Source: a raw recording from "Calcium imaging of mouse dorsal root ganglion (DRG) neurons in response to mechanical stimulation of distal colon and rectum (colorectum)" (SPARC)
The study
The authors remove mouse colorectum with its spinal nerves and dorsal root ganglia (T12 to S1) still attached, keep them in warm Krebs solution, stimulate the colorectum mechanically and then chemically, and image the ganglia to map which sensory neurons respond.

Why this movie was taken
It is one of many such recordings. It shows the S1 ganglion of a 19.7-week female, zymosan group. VGLUT2 sensory neurons express GCaMP6f (brighter when calcium rises); only a small share of them serve the colon. The stimulus, read from the file name, is probably graded distension (15 to 60 mmHg); onset times are not recorded. Top: widefield fluorescence, reduced in size. Bottom: same field, aligned, each spot's rise over baseline relative to its surroundings (black none, white 4%), lightly smoothed; it hides field-wide changes and can light up with movement, focus shifts or debris, and rings or crescents there are probably dust. 175 frames over about 35 s (estimated), one kept in 12, so brief events may be missed. Scale not recorded.

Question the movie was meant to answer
Do any neurons in this ganglion change their calcium signal during the recording, and if so where, when and for how long?

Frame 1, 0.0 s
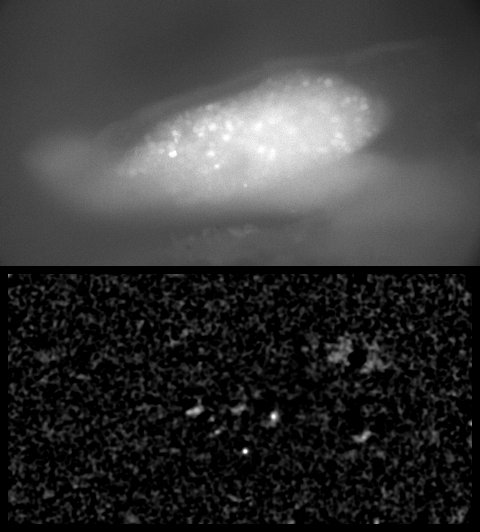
The system is the S1 dorsal root ganglion, a cluster of sensory cell bodies still wired to the colorectum. Each neuron sends one axon branch to the periphery and one toward the spinal cord; S1 afferents reach the colon mainly through the pelvic nerve. Stretch of the gut wall opens mechanosensitive channels in the endings, and the resulting spikes travel to the ganglion, where those invading the soma open voltage-gated calcium channels. GCaMP6f reports that calcium, rising within a fraction of a second and fading more slowly. The experiment, probably graded distension, asks which few neurons are driven by the gut; in the zymosan group, inflammation may have sensitised these afferents.

At present the ganglion looks largely at rest. Many round somata glow along its upper flank and at both ends, but steady brightness reflects indicator level and resting calcium, not firing. A compact rise coincides with a soma in the lower middle of the ganglion, a candidate for calcium already elevated. A second, at the lower margin, sits on a dot smaller than most somata, so it may be a small or partly focused cell, or debris. At the upper far end a dark disc inside mottling marks a place dimmer than its own baseline, which could be a soma with low calcium. The fainter elongated patches suggest movement or dust. One frame cannot show whether any of these is a transient.

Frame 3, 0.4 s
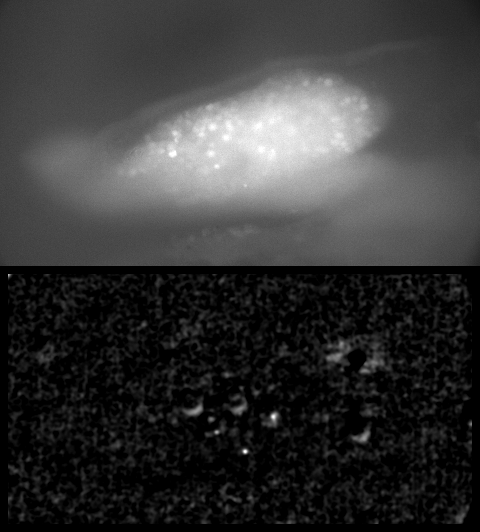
No neuron clearly begins a new calcium response in this interval, and the ganglion lies still, so there is no sign of a fresh volley arriving from the gut. The soma in the lower middle stays raised, with only a slight softening no larger than the flicker between frames. That persistence makes a momentary noise spike less likely, but 0.4 s is too short to separate ongoing firing from the slow clearance of calcium after earlier spikes. In large sensory cell bodies, pumps and mitochondria can take seconds to remove a calcium load. Drift in focus or in the baseline could also leave a steady excess here, so the cell remains a candidate.

The dot at the lower margin also persists without a clear change, which neither identifies it as a neuron nor rules out debris. The elongated patches now look more like crescents, which suits dust. The dark disc at the upper far end stays, and its place gains only about 1% against its surroundings, too little to call an onset but compatible with a soma whose calcium is still low.

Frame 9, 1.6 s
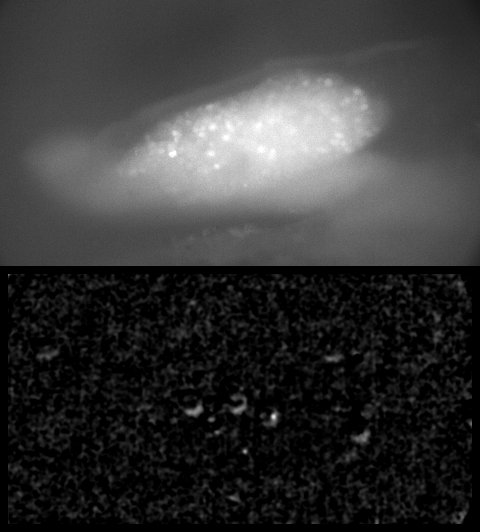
A neuron at the upper far end of the ganglion begins a strong calcium rise here, the first onset in the recording. Its place, a dark disc inside a halo, brightens slowly at first and then jumps between 1.2 and 1.6 s, when a distinct soma stands there in the raw image, nearly 15% brighter against its surroundings than at the start. A cell dimmer than its own baseline would look dark, with its halo created by comparison, so that baseline may include later activity. Spikes opening voltage-gated calcium channels could produce this speed. Neighbouring somata change by about 1% or less, and the ganglion neither moves nor loses sharpness, so a focus shift is an unlikely cause. The still tissue gives no sign that the gut is being pulled, which leaves spontaneous firing plausible, but the drive is unknown.

The lower-middle soma stays raised. Because nothing has moved, the ring beside it is better explained by a fixed dust pattern than by fresh displacement. The small marginal dot fades gradually in place, as settling calcium would, though debris is not excluded.

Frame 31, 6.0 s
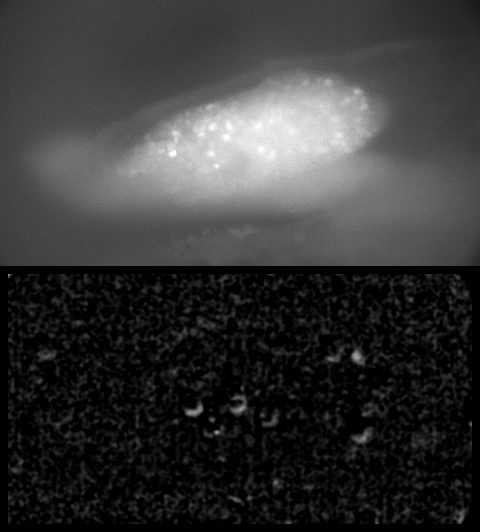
The neuron at the upper far end completes its calcium rise and then holds most of it. Its raw soma reaches a peak at about 2.2 to 3.0 s, roughly 26% brighter against its surroundings than at 0.0 s, and by 6.0 s has lost only about a tenth of that gain, although the rise map, which judges it against a baseline that includes the bright state, fades faster. Holding so much calcium for four seconds favours continued firing, or very slow extrusion, over a single brief burst followed by clearance. No neighbour rises with it, so this is one cell's activity, but whether distension drove it or it fired spontaneously is unknown.

The lower-middle soma loses its bright core by about 3.8 s, also dimming in the raw image by about 2%, while a faint crescent stays. The ganglion is still throughout, so this is probably the tail of an earlier transient, with dust explaining the crescent. The marginal dot vanishes by 2.4 s, raw spot included. It fades in place, which fits calcium being cleared in a small cell at least as well as drifting debris. The other crescents stay steady, as expected of dust.

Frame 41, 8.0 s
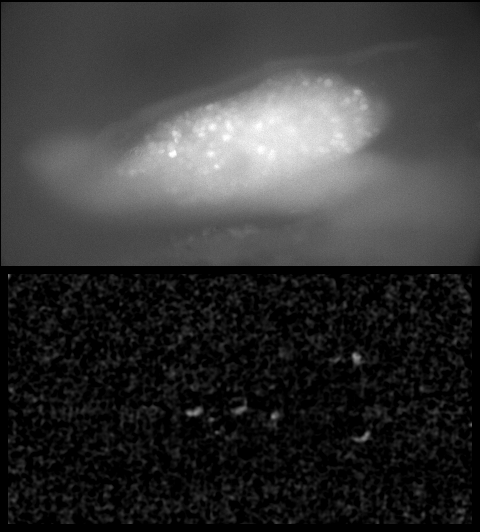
The whole ganglion is tugged aside from about 7.7 s, its first movement of the recording. Distending the colorectum could pull on the attached nerves in this way: shifts of this kind occur in another distension recording of this ganglion but not in one with fluid shear alone. This is therefore probably the start of a pressure step, although no pressure is recorded.

The upper far-end neuron keeps its calcium high. Its raw brightness is almost level through 8.0 s, more than six seconds after onset, so continued firing is likelier than ordinary clearance, though very slow extrusion would look similar.

The lower-middle neuron stops dimming at about 6 s and may be starting a small second rise. The faint crescent left at its position gathers into a compact spot at about 7.4 to 7.6 s and sits on a soma by 8.0 s, but the raw soma gains only about half a percent. This begins before the tissue moves, so displacement is not the whole cause; a few new spikes could be.

The other crescents thin, and the faint patch beyond the ganglion's near end fades with the shift, as dust would. No wider group of neurons is recruited.

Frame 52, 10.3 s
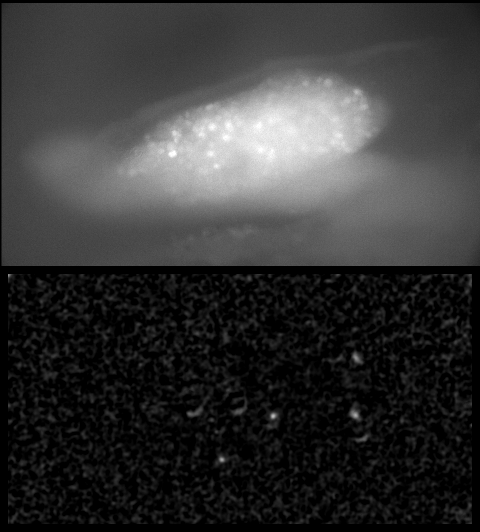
A second neuron at the ganglion's far end, near its lower edge, probably begins a calcium rise as the gut is pulled. Its compact signal appears at 8.2 to 8.4 s, about half a second after the ganglion moved aside, and its place brightens by about 4% in the raw image and stays bright to 10.3 s. The tissue hardly moves meanwhile, so spikes opening voltage-gated channels in the soma explain this delayed rise better than displacement does, although slow local creep of the tissue is not excluded. If the shift marks a first, low pressure step, this cell is a candidate low-threshold stretch afferent, a class that made up about a third of S1 colorectal afferents in a closely similar preparation (PMC6513768).

The lower-middle neuron's signal sharpens by 9.3 s and its raw soma is about 1% brighter than at 6.0 s, which supports a modest second calcium rise. The upper far-end neuron stays level, its calcium still high.

A small dot appears near the lower margin at 9.9 s and persists, brightening by about 2% without an obvious soma; a small cell or debris could do this. Only these few sources change, so there is no general volley.

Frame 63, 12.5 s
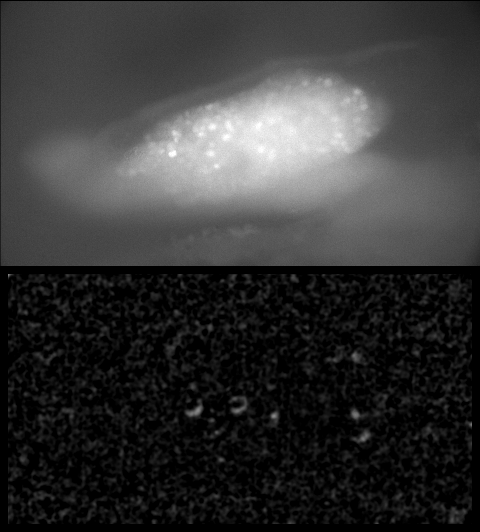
The ganglion moves most of the way back at about 12.4 s, after nearly 5 s aside. In a closely similar preparation distension was given as 5-s pressure steps (PMC6513768), so this is probably the end of a step, although the pressure itself is not shown.

The lower far-end neuron keeps its calcium raised through most of the pull, easing a little late on. Its signal is still there at 12.5 s, when the tissue has returned and the crescent beside it has already brightened. A soma that has yet to clear its calcium would behave this way; a spot made by displacement should have gone with the movement. The lower-middle and upper far-end somata also hold, and their slight dimming at 12.5 s comes with the movement, so it is not good evidence of synchronous clearance.

A spot at the ganglion's far tip stands out from 11.5 to 12.1 s, with the raw image about 1 to 2% brighter there, then fades. A few spikes could cause it, but one short rise is not enough to assign it to a neuron. The dot near the lower margin flickers, then fades around the return, still without a clear soma.

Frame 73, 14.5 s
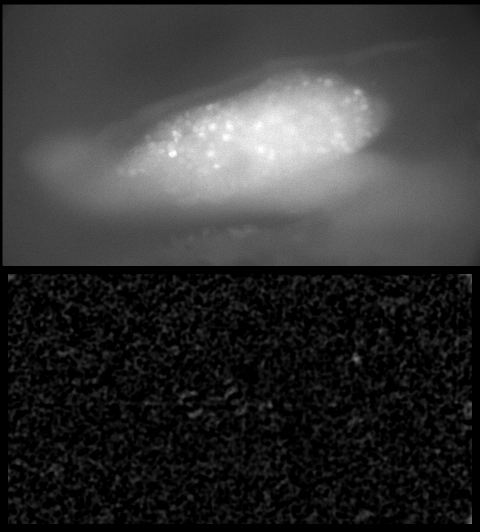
The lower far-end neuron clears much of its calcium now that the pull has ended. Its raw brightness falls by about two thirds of its gain between 12.5 and 13.8 s, although most of the tissue's return was over by 12.5 s. That lag fits pumps removing calcium after spiking stops, and strengthens the case that this cell was driven during the shift. From about 14.1 s the ganglion is tugged aside again, further than before and some 6.5 s after the first shift, probably by a second pressure step. The cell has not responded again by 14.5 s.

The upper far-end neuron stays bright throughout. Its map signal is faint and hard to separate from its surroundings from 12.9 to 14.1 s, but its raw soma changes by only about 1%, and a compact spot stands on it at 14.5 s. Calcium is therefore still elevated about 13 s after onset, which favours continued sparse firing, though slow extrusion remains possible.

The lower-middle neuron keeps its signal until about 13.1 s, then fades by 14.1 s. Part of this loss precedes the new shift, so pumps clearing a small second response would fit, but the sharp last part comes with the movement. No new neuron clearly joins in.

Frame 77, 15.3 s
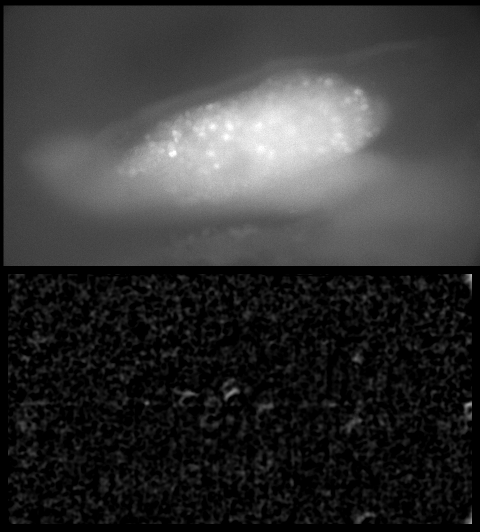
No neuron clearly begins to respond in the first second or so of the new pull, while the upper far-end neuron still holds its calcium excess about 14 s after onset. Its signal in the map is compact through 14.9 s, then fainter and less regular by 15.3 s, but its raw soma keeps its brightness, so it shows no recovery; continued firing remains the simpler reading.

A tiny spot appears at 15.1 s over the tapering near end of the ganglion and strengthens by 15.3 s. It falls close to a small soma on the upper flank, so a calcium onset is possible, but it is smaller than most somata and lies on a faint straight line crossing the field, which points to a camera artefact.

Arcs brighten together from 14.7 s, including one outside the ganglion and one beside the lower far-end neuron. Their shared timing, close to the shift, indicates dust displaced against the tissue. The neuron itself stays low in the raw image, so it gives no evidence yet of a second response, and there is no volley from the gut.

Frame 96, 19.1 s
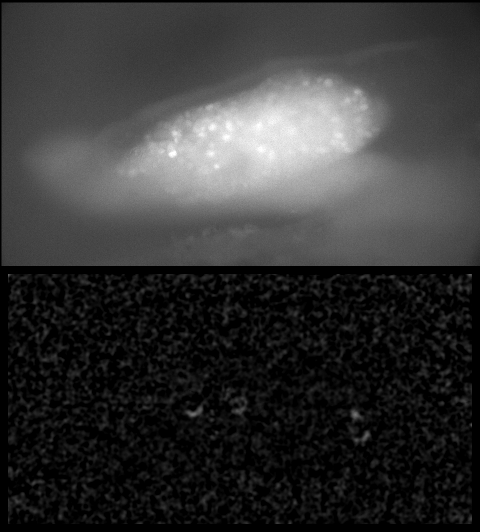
The lower far-end neuron probably responds again during the second pull on the ganglion. A compact signal grows beside the old arc from 15.7 to 15.9 s, about 1.5 s after this shift began, is clear by 17.3 s and holds to 18.9 s, with the raw image about 2% brighter there. At 19.1 s the tissue springs back, ending a shift of about 5 s, and the dust arcs reverse their curve, yet the spot keeps its place on the ganglion. Spiking during the pull, with calcium outlasting it, would explain this. The tissue creeps a little further at 15.9 s, so displacement may add to the signal, and the response looks smaller and later than the first.

The upper far-end neuron does not return to rest. Its signal in the rise map thins by 17.3 s and is hardly detectable by 19.1 s, but its raw soma is still more than 20% brighter against its surroundings than at the start, having lost less than a fifth of its gain. Very slow clearance or sustained firing could keep it there.

The near-end spot fades by 17.3 s and still cannot be assigned to a neuron. There is no sign of a wider volley.

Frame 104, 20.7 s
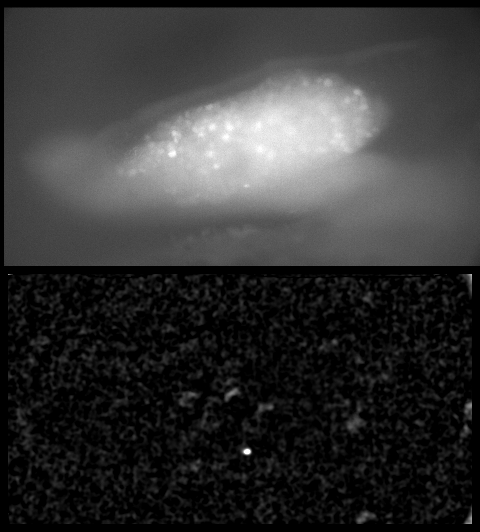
A neuron near the ganglion's lower margin fires into a strong calcium rise. Its signal is just detectable at 19.7 to 19.9 s, stronger at 20.1 s and at the display limit by 20.5 s, with a new bright spot at the same place in the raw image. The rise starts while the tissue is back near its resting position, some 0.8 s before the next shift begins at about 20.5 s, so a third pressure step, if that is what the shift marks, did not trigger it. The spot also keeps its place when the tissue moves at 20.7 s, while the dust arcs change shape. A build-up over about 0.8 s suggests a train of spikes loading the soma through voltage-gated channels. The site matches the dot that faded in the first two seconds to within about a pixel-sized fraction of a soma, so one source has probably risen twice. Its small size could mean a small-diameter nociceptor, or a soma only partly in focus; a tissue-bound particle coming into focus is less likely but not excluded.

The lower far-end signal fades over about a second after the tissue sprang back at 19.1 s, as calcium left by a finished burst would. No other neuron clearly joins.

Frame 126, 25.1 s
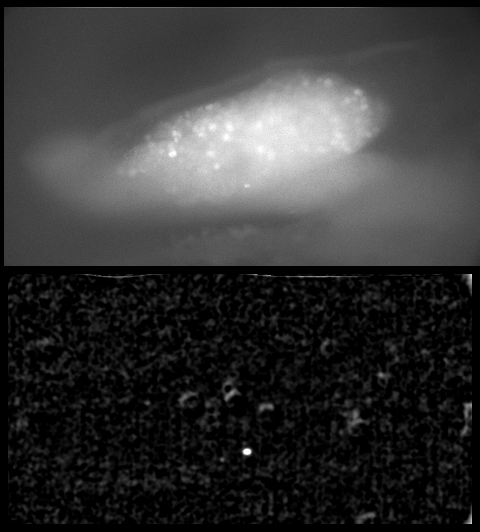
A small source at the ganglion's far tip probably produces a calcium transient during the third pull, while the neuron near the lower margin goes on rising. The far-tip signal appears at about 21.7 s, roughly 1 s after the shift began, peaks at 22.9 s and is almost gone by 25.1 s, before the tissue returns. The raw image brightens by about 8 to 9% at one fixed spot while the ganglion holds its position, which argues against displacement and passing debris. A short burst of spikes followed by pumping would fit this fast rise and slower fall. The same place brightened briefly at 11.5 to 12.1 s but not during the second pull, so distension is not clearly its drive.

The lower-margin neuron shows no recovery five seconds after onset. Its raw spot climbs further until about 23.5 s and then holds, so continued firing probably still matches or exceeds calcium removal.

The lower far-end neuron probably responds a third time: its raw brightness climbs from about 22 s, more than 1 s into the pull, by 1 to 2%. An overlapping dust arc blurs its outline, so this response is less certain than the first.

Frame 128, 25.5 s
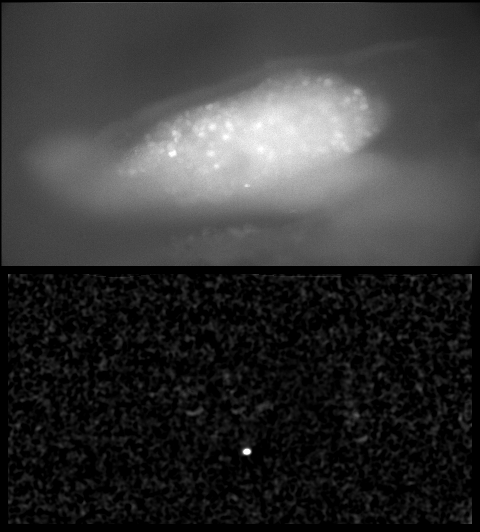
The ganglion springs back at about 25.4 to 25.5 s, ending a third shift of nearly 5 s, and the neuron near the lower margin is still strongly raised, more than five seconds after onset. Its signal stays compact and in place as the tissue moves, while the dust arcs nearby collapse to thin, reversed curves. That contrast is a second test, after 20.7 s, that its calcium rise is not produced by movement. Calcium entry from continued spiking probably still balances removal, because its raw spot holds close to its highest level.

The far-tip source is down to a trace at 25.3 s and undetectable at 25.5 s. Most of its fall came before the shift, which fits recovery, though the shift may have hidden the last part. The lower far-end patch loses much of its signal with the return, leaving a faint compact spot and an arc. Displaced dust therefore made part of the patch, while the spot that remains fits a neuron whose calcium has not yet cleared. No other neuron is recruited.

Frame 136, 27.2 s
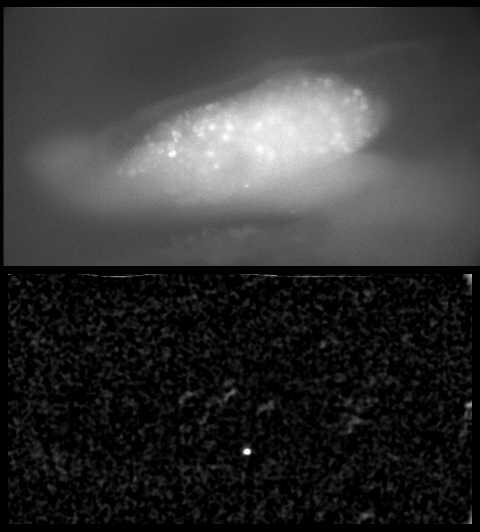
The neuron near the ganglion's lower margin begins to clear its calcium. The rise map is still at the display limit, but its raw spot starts to dim within a few tenths of a second of the tissue's return at 25.5 s and has lost about a quarter to a third of its gain by 27.0 s. The ganglion holds its position over this time, so movement does not explain the loss. Slower firing would let pumps and mitochondria gain on calcium entry in this way. The close timing could mean that the pull had been sustaining its firing, although the rise itself began before that pull, so coincidence is as likely.

The lower far-end neuron also falls back over about a second and a half, leaving only the dust arc, as it did after the earlier pulls. The far-tip source stays undetectable, which supports real recovery. The upper far-end soma remains bright in the raw image.

At about 27.2 s the ganglion is tugged aside a fourth time, again some 6.5 s after the previous shift, and the dust arcs change curve, while the lower-margin spot keeps its place. No other neuron is recruited yet.

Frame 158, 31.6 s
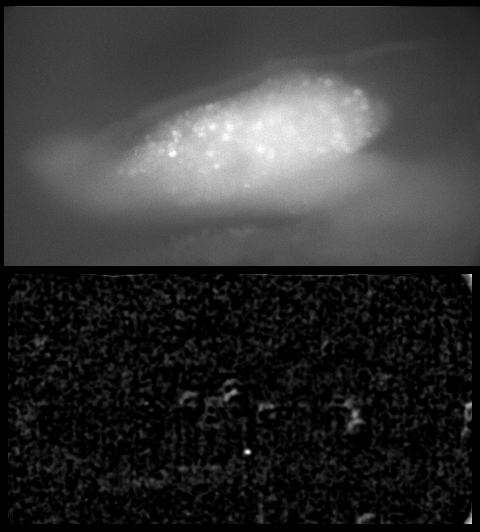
A neuron between the lower-margin cell and the ganglion's centre probably fires during the fourth pull, having been silent through the first three. Its signal is absent at 27.2 s and detectable at 27.4 s, within about 0.3 s of the shift; it peaks at 28.0 to 28.8 s, almost fades at 29.4 s, makes two smaller rises at about 30.0 and 30.9 s and is gone by 31.6 s. Its raw place brightens by about 4% while the tissue holds its position. If the steps rise in pressure, it could be a high-threshold stretch afferent, a class that answers only noxious pressures and formed nearly half of S1 colorectal afferents in a closely similar preparation (PMC6513768). One response cannot establish that.

The lower-margin neuron goes on clearing its calcium. Its signal stays in place but shrinks by 30.2 s, and its raw spot, less than half its peak gain, then almost levels off, so some firing may persist.

The far-tip source brightens briefly again at 28.0 s, at the same spot as at 22 to 25 s. The lower far-end neuron rises by 1 to 2% after about a second of the pull, probably a fourth, weak response, though a dust arc still overlaps it.

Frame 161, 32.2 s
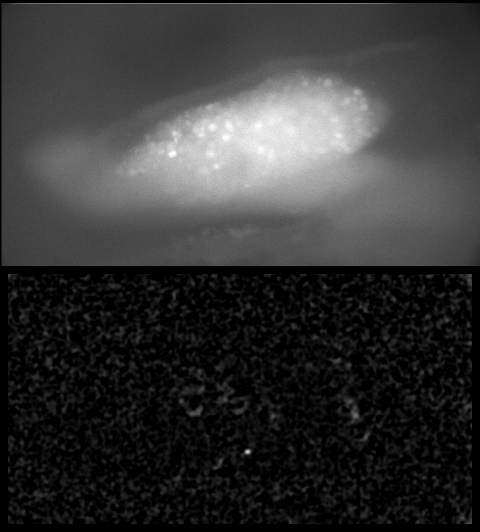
The neuron near the ganglion's lower margin is still raised, about 12 s after onset, and slowly clearing. Its signal stays compact and in place, but is slightly smaller and dimmer by 32.2 s, over a faint raw dot. So small a loss in 0.6 s fits pumps and mitochondria removing the last of a large load, perhaps slowed by occasional spikes, although the tissue's movement could contribute.

The ganglion springs back between 32.0 and 32.2 s, ending the fourth pull after about 5 s. That movement again separates tissue from optics: the dust arcs fade from 32.0 s and reverse their curve by 32.2 s, while this cell does not move. Within the lower far-end patch the arc breaks away, but a faint compact core keeps its place on the ganglion, as after the earlier pulls. A neuron whose calcium outlasts the stimulus would leave such a core, though residual local displacement remains possible. The neighbouring central source does not return and no new neuron is recruited.

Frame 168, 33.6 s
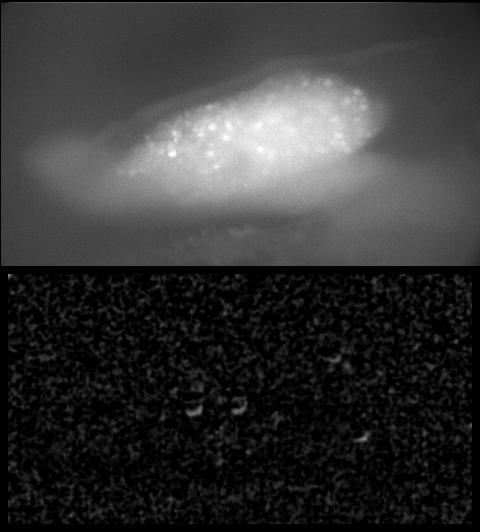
The neuron near the ganglion's lower margin finishes most of its clearance, ending a rise of about 13 to 14 s. Its signal fades in place from 32.4 s, is a trace by 33.0 s and nearly undetectable by 33.6 s, when its raw dot is hard to see. The dust arcs hold almost steady, so displacement is unlikely. The fall follows a near-plateau and starts about when the pull ends, which would fit firing that continued and then stopped.

The source toward the centre brightens again at 32.4 to 32.8 s, just after the tissue returned, and fades by 33.0 s. One more short burst, perhaps on release of the gut, could explain it. The lower-middle neuron also shows a small, soft rise from about 31.8 s, greatest near 33 s and fading by 33.6 s; it is only about 1%, so it stays doubtful.

A spot at the far tip at 33.0 to 33.2 s lies exactly where the earlier far-tip transients arose, so it may be another brief burst. The lower far-end core fades over about a second after the pull while its dust arc remains, consistent with recovery. No lasting response replaces these.

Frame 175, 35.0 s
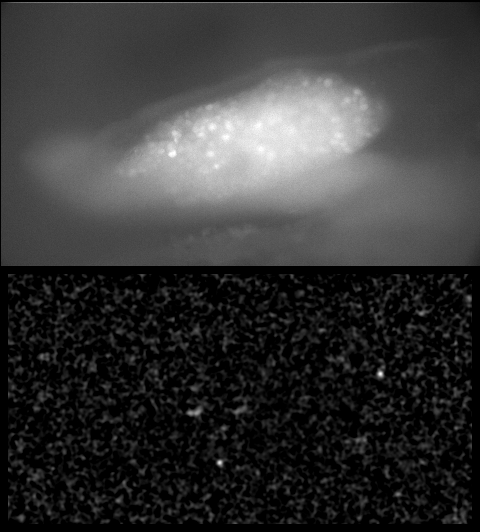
Two sources at opposite parts of the ganglion, one at the far tip and one near the lower margin, probably begin calcium rises almost together. Both are faint at about 34.2 s, compact by 34.6 s and brighter to 35.0 s, and each place gains about 2 to 3% in the raw image. The ganglion has not moved since it returned at about 32.2 to 32.4 s, so displacement does not explain the onset, and no new pull on the gut accompanies it. Spontaneous firing or discharge outlasting the stimulus would fit; shared gut input or coincidence cannot be separated from two cells. The final step is less certain, because the background becomes grainier at 35.0 s.

The far-tip source lies where it rose at 22 to 25 s and briefly at other times, so it is probably the same cell firing again. The lower spot is not the neuron that faded by 33.6 s: it lies several soma widths away, toward the near end, close to the small dot seen at 9.9 to 12 s and perhaps the same cell. The upper far-end soma is still bright in the raw image. The recording ends before either new rise recovers, so their durations remain unknown.

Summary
The S1 ganglion holds cell bodies of afferents, some serving the colon. Spikes invading a soma open calcium channels; GCaMP6f brightens, then dims as calcium is cleared.

The ganglion is tugged aside four times for about 5 s each: at 7.7 to 12.4, 14.1 to 19.0, 20.6 to 25.4 and 27.1 to 32.1 s. A second distension recording of this ganglion and one from a saline mouse show the same pattern, and a shear recording none, and a closely similar preparation used 5-s steps of 15, 30, 45 and 60 mmHg (PMC6513768). The shifts therefore probably mark the pressure steps.

The lower far-end neuron rises during all four pulls, most in the first (about 4%), lagging by about 1 s on average and fading over 1 to 2 s after release, whereas dust changes at once. A central source fires only from the fourth pull, in three bursts, with one more just after release. The far-tip source rises at 21.7 to 25 s, briefly at about 12, 28 and 33 s, and again at the end. Two strong rises do not begin with a pull: the upper far-end neuron at 1.2 to 2 s and the lower-margin source at 19.7 s.

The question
Yes, a few sources change. The upper far-end neuron gains about 26% by 2.4 s and keeps roughly 70% of that gain at 35.0 s, so it never recovers. The lower-margin source is raised until about 2 s, then from 19.7 to about 33.6 s, peaking at 23 to 25 s. The lower far-end neuron probably follows the four steps, and the same place does so in the other distension recording. The lower-middle soma dims to 6 s, rises slightly to about 11 s and is low by 16 s. The central and far-tip rises are probable; both places also brighten in the shear recording, so they are not specific to distension. The final pair is cut off by the end.

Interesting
1. The lower far-end neuron could be a low-threshold stretch afferent whose response weakens over repeated steps. I am fairly sure of the timing, less sure of the size, because a dust arc overlaps it and slow local creep could mimic it. Recording pressure with the images, then blocking sodium channels, would test this.

2. The upper far-end neuron switches on before any pull and stays bright. Neighbours, sharpness and position do not change, so a focus shift is unlikely; sustained spontaneous firing or very slow clearance could explain it. Recording spikes from its axon would separate them.

3. The lower-margin source rises twice at almost one place, with about 17 s of quiet between. The second rise starts before the third pull, but its decline starts as that pull ends. It may be a small nociceptor firing in long bouts; a particle moving through focus is less likely. Unstimulated recordings, and vehicle-treated mice with colon neurons retrogradely labelled, would show whether such firing is spontaneous and raised by zymosan.

